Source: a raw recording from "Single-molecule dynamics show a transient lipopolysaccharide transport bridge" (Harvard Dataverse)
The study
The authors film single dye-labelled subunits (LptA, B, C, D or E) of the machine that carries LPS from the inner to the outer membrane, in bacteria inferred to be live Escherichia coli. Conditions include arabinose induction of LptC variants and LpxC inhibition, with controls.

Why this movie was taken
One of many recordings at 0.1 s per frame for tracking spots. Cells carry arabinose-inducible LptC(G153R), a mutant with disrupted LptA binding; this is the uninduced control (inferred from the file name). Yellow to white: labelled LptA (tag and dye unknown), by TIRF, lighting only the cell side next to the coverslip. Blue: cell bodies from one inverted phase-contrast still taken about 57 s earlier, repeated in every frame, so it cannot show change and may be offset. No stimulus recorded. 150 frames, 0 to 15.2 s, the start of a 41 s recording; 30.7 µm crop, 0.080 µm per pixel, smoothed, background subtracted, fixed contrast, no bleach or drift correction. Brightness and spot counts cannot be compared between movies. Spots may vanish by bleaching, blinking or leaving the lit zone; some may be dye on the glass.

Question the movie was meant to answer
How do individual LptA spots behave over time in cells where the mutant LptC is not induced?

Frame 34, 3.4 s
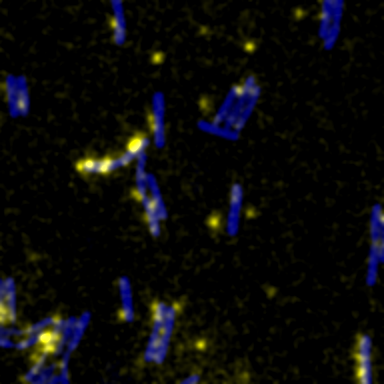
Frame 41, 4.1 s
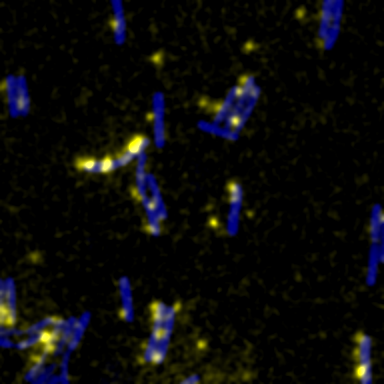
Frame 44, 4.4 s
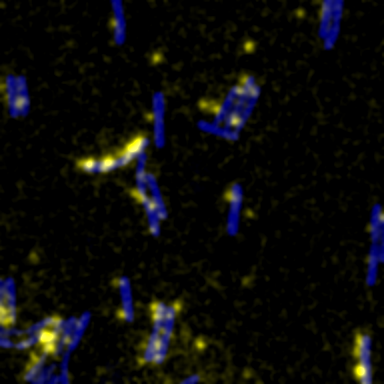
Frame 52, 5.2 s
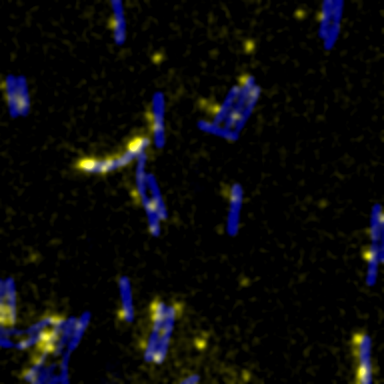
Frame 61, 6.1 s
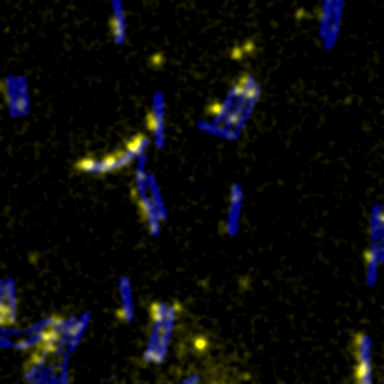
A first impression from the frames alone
Off-cell spots step between faint and bright levels in place, just like the lone cell's 'second LptA joining' hold. Seen in frames: the spot beyond the lower side-by-side pair is faint by about 3.4 s, bright at about 6.0 to 8.1 s, then faint again at the same place. The spot beyond the short cell appears faint near 9.1 s, is bright at about 11.8 to 12.5 s, and is faint again by 12.9 s. The spot beside the lone cell is bright at 12.9 s, dimmer at 13.9 to 14.7 s, and very bright at 15.0 s. This is the same pattern read in the lone cell as LptA docking beside LptA (faint, bright from 6.4 to 12.0 s, faint). Inference: two-level brightness on a standing spot is common where no bridge should exist. Dye photophysics, dyes in clusters or several dyes per particle can therefore explain the apparent docking at used sites. If the off-cell objects are LptA, its known ability to oligomerise is another option.

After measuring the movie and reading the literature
Glass-stuck spots can double in brightness too
In one movie two fluorescent spots on bare glass beside the bacteria about doubled in brightness and fell back, and a third doubled near the end, so a brightness step alone cannot prove that two LptA molecules joined; why the glass spots do this is untested.

The decisive controls, free dye, fixed cells and unsmoothed traces, do not exist in this set, so the cause of the glass steps is untested.

LptA carries LPS across the periplasm, and a brightening LptA spot could be read as a second LptA joining. The first reader offered three glass spots that step alike. I find 2 of 3 show the full pattern. The spot beyond the short cell goes 8.2k, 15.3k, 7.4k with a 15 nm shift at the up-step; the one beyond the lower pair goes 11.4k, 25.8k, 14.2k, its top level approximate because it saturates. The third, beside the lone cell, fades from 16.8k to 12.8k and doubles only in the last 4 frames, close to a cell.

The two spots differ. The lower-pair spot shifts 72 nm and 62 nm back, against 10-27 nm in controls. Planted second emitters 128 nm away were found in 12 of 12 trials, with 0 of 12 false calls. So one dye changing brightness is excluded in 1 of 2; the other is open. Adsorbed material with more than one emitter is my best account (about 60%). Two co-located steps in the main movie exceed random landing (0.026 expected within 160 nm), if the glass is uniform.

Against 'common': 6 steps in about 730 spot-seconds over six movies, and only the 2 in this movie survive all 24 settings. Three of 5 other movies have an event at default settings, 0 of 5 at the strictest. Several glass spots stay flat throughout.

Against 'just like the lone cell': its size pattern matches (6.4k, 15.9k, 6.4k), but its up-step carries a 70-80 nm shift. Against docking there too: a mobile neighbour appears apart at frames 40-41 and 49-51, with none in the 1.2 s before the hold at frame 64, so no track leads into it. The evidence favours a second emitter nearby or movement of the first; it shows no binding. The lower-pair spot shows that even a shifted step occurs off cells.

Smoothing, clipping and the 15 s excerpt limit step sizes and dwells, but cannot make one spot step while neighbours stay steady. On-cell and glass populations differ in step rate and shift frequency, but crowding confounds both.

The source paper could not be opened. The nearest opened paper, PMC3774629, already shows sticking dye conjugates corrupting TIRF tracking. What is left is a small in-movie control: 2 glass spots in one movie, a caution about reading steps as docking, not a result on LPS transport.

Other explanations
(1) One dye switching brightness: excluded in 1 of 2 robust spots (lower-pair shift); open for the short-cell spot, where the test would have seen an emitter 128 nm away but often not one at 64 nm or less. About 18%. 
(2) Several dyes on one small particle: fits the short-cell spot, not a 130 nm separation unless the particle is large; part of the leading family. 
(3) LptA joining LptA on glass: possible for the short-cell spot only; nothing shows the objects are LptA. About 4%. 
(4) Chance landing: improbable for both, possible for one. About 18%. A bright neighbour lies 8-20 px from the lower-pair spot only in frames 5, 57 and 58, just before the frame 60 step, but none is seen in frame 59 and this is one event. 
(5) Display, focus or drift: rejected for the steps. Frame mean is flat over 55-65, steady spots do not step, drift is about 1 px, the minimum frame difference shows no repeats. 
Lone cell: the before/bright shift (70 nm, chi2 56; about 80 nm, chi2 31) exceeds controls, favouring a second emitter nearby or movement of the first over switching at one point. Against an arrival: the mobile neighbour is seen apart only in frames 40-41 and 49-51, and none in the 1.2 s before frame 64, so no incoming track ends at the hold. The 26 nm shift at the down-step is not significant.

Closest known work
Nearest opened: PMC3774629 (passages): dye conjugates stick to the substrate, giving immobile spots that bias TIRF tracking, mainly by dye hydrophobicity. Same: off-target immobile spots that cannot just be discarded. Differs: EGFR affibody on mammalian cells, diffusion not steps. What is left as new is only the in-movie instance: 2 glass spots that double and return in an LptA movie. 
PMC9735909 (opened, passages): review of adsorption and blinking; no two-level docking mimic in the passages read. 
PMC10821931 (opened, passages): single-dye blinking analysed by change points; different dyes and setting. 
PMC9302895 (abstract only): counting emitters in diffraction-limited clusters with photophysics included. 
PMC5575297 (abstract only): a monomeric LptA mutant; stable LptA oligomers not strictly essential.

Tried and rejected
Failed scripts were rerun. Difference-image fits hit the width limit where pixels saturate and were dropped for masked, fixed-width, drift-corrected fits. The frames are smoothed, enlarged, background-subtracted, clipped 8-bit data and an excerpt of 15 of 41 s: these can distort step size, merge close emitters and hide later levels, but local steps beside steady spots are not made by them; TIRF shows one plane only, so height changes also stay possible. 
On-cell comparisons point against equating cells and glass but are confounded by crowding and movement: step rate 2.2 against 0.82 per 1,000 spot-frames (p 0.007, frames not independent); shifts significant in 24 of 56 on-cell steps, 1 of 6 off-cell, 0 of 75 short steady comparisons, though one longer steady comparison reached chi2 19.4. Of the other 4 off-cell steps none shifts, with errors of 17-40 nm per axis. Six dwells (0.5-2.1 s) are too few for a distribution. The lone-off step is outside the detector's limits.

